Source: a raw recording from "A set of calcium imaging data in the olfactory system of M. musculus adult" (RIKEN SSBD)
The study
In vivo two-photon GCaMP imaging of adult mouse olfactory sensory neurons, their axon terminals in glomeruli, and mitral/tufted cells, comparing activity during nasal airflow (natural breathing, artificial sniffing or continuous flow) and during odors at several dilutions.

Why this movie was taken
It is one of many trials, not chosen for what it shows; a continuous-airflow trial with the same odor is also in the set. It films olfactory bulb mitral/tufted cells (dendrites in glomeruli, inferred) with octylamine 1:100 and periodic airflow, one artificial sniff per 0.6 s (odor and airflow inferred from labels; sniff period also from the series' signals). GCaMP variant and genotype are not given. Both panels show the same 509 x 24 µm strip, 0.66 µm per pixel. Top: gray fluorescence. Bottom: dF/F against the mean of 47-52 s; black no change, red +30%, yellow +80%, white +150% or more, blue -25%, cyan -50%. 207 frames, 0.106 s apart, each the mean of 3 scans, cover 47.0-68.8 s of a 76 s recording. Odor onset near 54 s is only inferred; offset is unknown. There is no breathing trace and no motion or bleaching correction, so shifts can mimic signal.

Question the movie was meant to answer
Does fluorescence in this strip change with the sniff cycle or around the inferred odor time, and if so where, when and in which direction?

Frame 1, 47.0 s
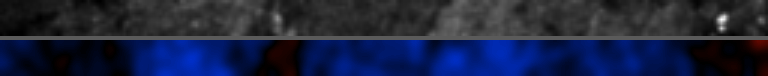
The strip crosses the glomerular layer of the olfactory bulb, where GCaMP probably reports calcium in the apical dendrites of mitral and tufted cells. In the mouse, sensory neurons expressing one receptor converge on a glomerulus and release glutamate onto these dendrites, while local periglomerular and short-axon cells inhibit them. Each sniff can drive this circuit even without added odor, because airflow itself activates many sensory neurons, partly through mechanical sensitivity. Here artificial sniffs arrive about every 0.6 s, and octylamine is inferred to follow near 54 s, so the experiment asks whether odor strengthens, suppresses or retimes an existing rhythm.

At this moment, before the inferred odor, the dendrites sit in a low-calcium state: most of the strip is 8-15% below its own 47-52 s mean, and nearly a fifth below in the deepest patches. These broad patches coincide with diffuse neuropil, probably separate glomeruli, and are separated by territory near or slightly above the mean, including the area around the small bright structures, perhaps somata or dendrite pieces. A shared drop fits the trough between sniff-driven calcium rises, but one frame cannot prove that; a focal shift or slow drift could also lower the signal. The coming cycles will test it.

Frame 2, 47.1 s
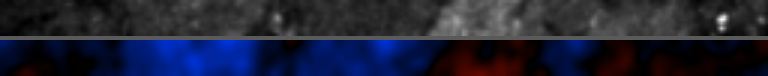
Calcium has probably risen in the dendrites of one glomerulus ahead of its neighbours. Within about 0.1 s, the brighter neuropil patch just past the middle of the strip goes from roughly a fifth below its baseline mean to slightly above it, and the tissue on its far side also climbs to near the mean. The two broad patches on the other side stay low. So abrupt a rise across a whole patch suggests synchronized receptor-neuron input, with glutamate depolarizing many mitral and tufted dendrites together and calcium entering through NMDA receptors and voltage-gated channels.

The uneven timing makes slow drift or a uniform loss of signal less likely, though a local tissue shift remains possible. In other olfactory bulb recordings, glomeruli fire at different phases of the sniff, so the low patches may be later or only weakly driven by airflow. Odor is not yet expected; a repeat about 0.6 s later would support sniff locking.

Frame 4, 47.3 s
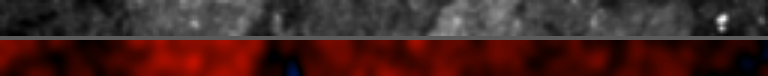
The lagging glomeruli have now joined the rise, so the two low patches were late rather than weakly driven, the first of the options left open earlier. The broad neuropil patch on the near side swings from about a fifth below its mean to roughly a fifth above it within 0.2 s and is now the strongest in the strip. Its neighbour rises more modestly, while the early, brighter glomerulus has already slipped back slightly from its peak.

Staggered peaks like these probably reflect differences in when receptor-neuron input arrives, with periglomerular inhibition perhaps delaying some glomeruli further; GCaMP's slow kinetics blur the true lag. In other work, tufted cells fire earlier in the sniff than mitral cells, but the cell types cannot be separated here.

The gap between the two late patches and the bright compact structures barely respond and hold their positions, arguing against sideways tissue movement, though not a focal shift. With odor not yet expected, airflow is the likely drive.

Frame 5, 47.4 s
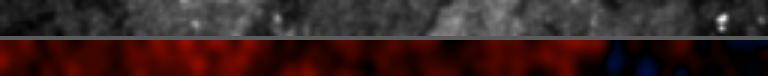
The sniff-driven calcium wave is probably starting to ebb, unevenly along the strip. The late, broad glomerulus still holds the widest elevation but has slipped from about 18% to 12% above its mean, and the neuropil between it and the bright glomerulus has faded further, from about 11% to 6%. Beyond the bright glomerulus, the far territory that rose early now dips slightly below its mean in patches, so early risers may also be early fallers. Only a narrow strip between the bright glomerulus and that far territory, and the small patch on the other side of the broad glomerulus, are a few percent higher than 0.1 s ago, changes too small to call separate late responses from one frame.

As receptor-neuron input wanes, pumps and exchangers presumably clear calcium from the dendrites, perhaps helped by periglomerular inhibition; GCaMP's slow unbinding would make true calcium fall sooner than fluorescence. The bright compact structures stay put, so sideways movement is unlikely, but a focal shift is not excluded. A renewed trough near 47.6 s would support the sniff rhythm.

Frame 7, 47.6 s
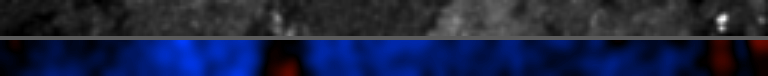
The dendrites have returned to a low-calcium state about 0.6 s after the first trough, as expected if airflow drives the circuit once per artificial sniff. The fall is staggered like the rise: the bright glomerulus, the far territory and the neuropil between the two main glomeruli are already 5-6% below their means at 47.5 s, while the late, broad glomerulus is still near its mean. It then falls to about a sixth below, a fifth in its deepest patches, now the deepest in the strip. Late risers therefore also fall late.

Probably receptor-neuron glutamate release has paused between sniffs, and extrusion and buffering clear dendritic calcium. A fall this quick suits a fast GCaMP variant: in other work GCaMP6f follows sniff-locked tufted-cell activity with a delay of roughly 70-80 ms [PMC7378796]. The gap between the broad glomerulus and the in-between neuropil stays slightly above its mean, much as in the first trough. Its cells may be out of phase, but a focal shift repeating with each cycle could produce the same contrast, so one full cycle supports sniff locking without proving it.

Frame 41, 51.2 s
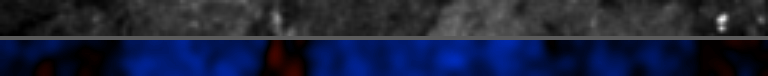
The bulb circuit is still in its pre-odor, airflow-driven rhythm: the dendrites return to much the same low-calcium state as at 47.6 s, 3.6 s later, or six sniff periods. Over the latest cycle, the bright glomerulus and far territory again rise first and dip below their means first. The broad glomerulus again rises about 0.1 s later, from about a sixth below its mean to roughly a fifth above within 0.2 s, then falls about as quickly. The neuropil just past the gap peaks with it but fades sooner.

This recurring order strengthens the case for sniff locking, with lags probably set by receptor-neuron timing and local inhibition. In two trials of this set with continuous airflow the rhythm nearly vanishes, to at most about 2.5% against 8-16% in the sniffed glomeruli, so airflow pulses rather than heartbeat drive it. The broad glomerulus shows no clear drift in baseline or swing, a stable reference for judging any odor effect; the bright glomerulus's peaks have slipped from about 13% to 4%, through mild adaptation or bleaching.

The gap's out-of-phase behavior looks less reliable than I suggested: it was slightly below its mean in the preceding trough, though above again now. A focal shift repeating with each airflow pulse remains possible, although it would have to mimic staggered timing.

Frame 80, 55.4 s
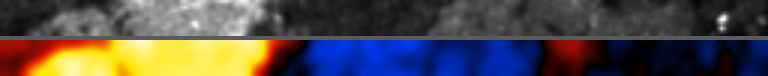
Octylamine has probably reached the epithelium, and the circuit now answers its sniff with a glomerulus-specific pattern. The dendrites were still in their usual trough at 54.7-54.8 s. Calcium in the broad glomerulus then climbs to 150% above its mean or more by 55.1 s, and the smaller glomerulus beside it rises to about 100%. Both remain high at 55.4 s, a phase at which they used to sit at or below their means, probably because strong receptor-neuron input outlasts the sniff and clearance lags.

The bright glomerulus and far territory also respond above their airflow level, peaking near 40% and 60%, but fall below their means again within the cycle, so their input is probably weaker or briefer. The broad glomerulus now rises only about 0.04 s after the bright one, instead of about 0.1 s, as stronger drive would allow.

The neuropil just past the gap loses its usual rise and sinks from about a tenth to nearly a fifth below its mean, lower than its airflow troughs, suggesting periglomerular or short-axon inhibition, or reduced input. Opposite changes beside stable compact structures make a focal shift unlikely.

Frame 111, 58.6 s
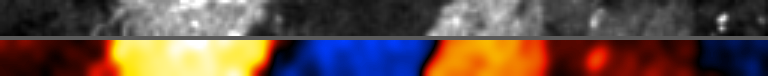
The odor response has split into sustained, growing and adapting components, all sniff-paced. The small glomerulus beside the broad one loses its strong calcium rise almost at once: from about 100% it is back at baseline by 56.1 s, within about 1 s, and later stays at most about 30% above its mean. The far territory adapts more gradually, from near 60% on the first sniff to about 20%, and its rise moves ahead of the bright glomerulus by 0.05-0.08 s. The bright glomerulus instead builds from about 40% to 60% over the first three or four sniffs and then holds. The broad glomerulus still peaks near 140-150% on every sniff and drops to 45-50% between sniffs, a depth it reached by the second odor sniff, so its drive is steady rather than relaxing. The bright glomerulus leads it by about 0.1 s again, so the near-simultaneous rise of the first odor sniff did not last.

In other work, glutamate input to mitral and tufted dendrites itself adapts, facilitates or is suppressed over successive inhalations, and dendritic calcium follows it [PMC8059884]. Receptor-neuron adaptation or synaptic depression is therefore a good candidate for the fading patches, with lateral inhibition possible; a field-wide odor loss fits poorly.

The neuropil between the main glomeruli stays about a fifth below its mean with only a faint sniff ripple, consistent with sustained inhibition or lost excitatory drive.

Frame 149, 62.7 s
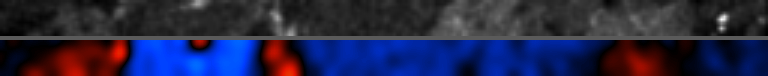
The odor-driven excitation ends abruptly after the sniff at 60.5 s, and the circuit enters a rebound state rather than its original baseline. The dendrites of the broad glomerulus miss their next peak and pass below their mean by 61.2 s; they now sit about a tenth to a quarter below it, with only a weak sniff-paced rise. Its receptor neurons may be adapted and so less responsive even to airflow; synaptic depression, lingering inhibition or calcium-activated potassium currents could also contribute.

Other cells respond to the ending itself. A glomerulus-sized patch between the bright glomerulus and the far territory gives its largest rise of the trial, about 50% at 61.0 s, and falls back by 61.4 s. A repeat sniffed trial shows the same burst. Release from lateral inhibition is a likely cause; offset-responding juxtaglomerular neurons are known in the mouse bulb [PMC3578271].

The bright glomerulus swings again from about a fifth below its mean to slightly above it, and the in-between neuropil regains its rise from 61.6 s, so its suppression was reversible. Structures on the broad glomerulus's outer edge fade slowly, perhaps juxtaglomerular cells still clearing calcium, while cells in the gap on its other side begin rising only now, in the sniff troughs. The small glomerulus and far territory have also reversed phase, peaking when the bright glomerulus is lowest. The compact structures show no matching sniff-locked shift, so a change in neural timing is more likely than a cyclic focal shift.

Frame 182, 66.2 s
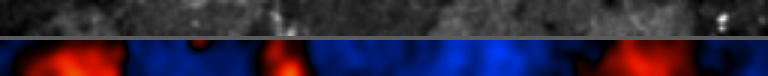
The broad glomerulus has largely emerged from its post-odor depression and follows the sniff again. Its dendrites, nearly a quarter below their mean at 62.7 s, now swing from about 11% below to 14% above, peaking around 65.8-65.9 s, close to the pre-odor peak though with a shallower trough. Receptor-neuron adaptation, synaptic depression or lingering inhibition has therefore probably relaxed within about 4 s. The in-between neuropil has a brief airflow rise near its old size. The timing is not yet restored: the bright glomerulus leads the broad one by only about 0.05 s, half its earlier lead.

The outer-edge structures have faded to within about a tenth of their mean, consistent with slow clearing. The gap cells on the other side instead keep a sniff-locked cycle, near their mean when the broad glomerulus peaks and about a fifth above it 0.3 s later. The small glomerulus and far territory share this antiphase, having risen roughly with their neighbors before odor. Loss of early excitation, leaving sniff-phased inhibition to set the timing, could reverse them.

A brief tissue shift of about 1 µm passes at 63.6-64.7 s and alters the compact structures, but the antiphase is present before and after it, while those structures hold still across the sniff cycle. A repeating focal shift is therefore a poor explanation, though not excluded.

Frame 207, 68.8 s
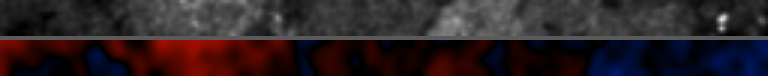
The circuit has settled back into an airflow-paced rhythm, but not quite the original one. The broad glomerulus's dendrites now peak about 12-19% above their mean, as before odor, but fall only 3-10% below it, against about a sixth below then, so calcium probably clears less completely between sniffs; slow drift could do the same. The bright glomerulus still falls and begins recovering first, reaching about a sixth below at 68.6 s, near its pre-odor swing, and its lead over the broad one is still shorter than before odor. The in-between neuropil rises to about 14%, back within its pre-odor range.

The small glomerulus, the far territory and the gap cells still peak in the bright glomerulus's trough, about 0.3 s after its rise, seven seconds after the odor response ended. Before odor, the first two rose with the main glomeruli, so odor has left a lasting change in their sniff phase, perhaps because adapted receptor input exposes inhibition.

The compact structures briefly lose their paired appearance at 68.5-68.7 s and recover within about 0.3 s, a displacement of about 1 µm. This is a single tissue twitch rather than a cyclic movement, since those structures hold still through the sniffs just before it. It could distort the last cycle but does not account for the repeated antiphase signal or for the broad glomerulus's much larger, reversible odor response.

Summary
Receptor neurons drive mitral and tufted dendrites within glomeruli, while local interneurons inhibit them; GCaMP probably reports the resulting dendritic calcium. From 47.0 to about 54.8 s, calcium rose and fell every 0.6 s, as expected if airflow alone excites the receptor neurons. The bright glomerulus led, and the broad one followed about 0.1 s later, peaking about 6-23% above its mean.

At about 54.8 s, octylamine probably arrived. The broad glomerulus reached 150% or more by 55.1 s and kept a steady sniff-paced response, between about 45% and 140-150%. The bright glomerulus built from about 40% to 60% over the first sniffs, the far territory adapted from about 60% to 12%, and the small neighbor fell from about 100% to baseline within about 1 s. Neuropil between the main glomeruli stayed about a fifth below its mean, suggesting inhibition or lost input.

The last odor-driven peak came at 60.5 s. The broad glomerulus was below its mean by 61.2 s, while a patch between the bright glomerulus and far territory gave a brief offset burst of about 50% at 61.0 s. The kymograph, at the broad glomerulus's edge, shows a slower decay over roughly 61-65 s. The broad glomerulus regained near-baseline peaks by 65.8 s. The small glomerulus and far territory stayed reversed in sniff phase to the end.

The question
Yes, for this strip. Around the inferred odor time, fluorescence rises strongly in the broad glomerulus (54.9-60.9 s) and less in the bright glomerulus and far territory, rises only briefly in the small glomerulus, and falls in the in-between neuropil. The broad glomerulus then undershoots, deepest at 62.0-63.2 s. A repeat sniffed trial reproduces these changes. Fluorescence also follows the sniff: the pre-odor rhythm is 8-16% in the main glomeruli and the neuropil around them, but at most about 2.5% in two continuous-airflow trials, so it depends on the airflow pulses. Tissue movement is a poor explanation: the compact structures show almost no sniff-locked displacement (under 0.1 µm) and shift clearly only in brief twitches, chiefly at 63.6-64.7 and 68.5-68.7 s. Small focal shifts cannot be fully excluded from one plane, there is no airflow trace, and no blank-odor trial shows that octylamine itself is the cause.

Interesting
1. The small glomerulus and far territory rise roughly with their neighbors before odor but peak about 0.3 s after the bright glomerulus from 61 s to the end; gap cells share the late phase. The reversal recurs in the repeat sniffed trial and is nearly absent with continuous airflow. Adapted receptor input exposing sniff-phased inhibition could explain it. The timing change is fairly secure, the mechanism a guess. Test with GABA-receptor blockade and paired imaging of receptor terminals and dendrites.

2. A patch fires at odor offset (61.0 s), strongly in both sniffed trials and weakly with continuous airflow. Release from lateral inhibition is possible; offset-responding juxtaglomerular cells are known [PMC3578271]. Test by varying odor duration with cell-type-specific GCaMP.

3. The bright glomerulus answers the odor at 40-60% with sniffed airflow but by less than 10% in the continuous-airflow trials, while the small glomerulus responds alike in both. Airflow pulses may gate or add to weak odor drive, unless odor delivery differs between the modes. Test with matched odor concentration at the nose and a recorded airflow trace.

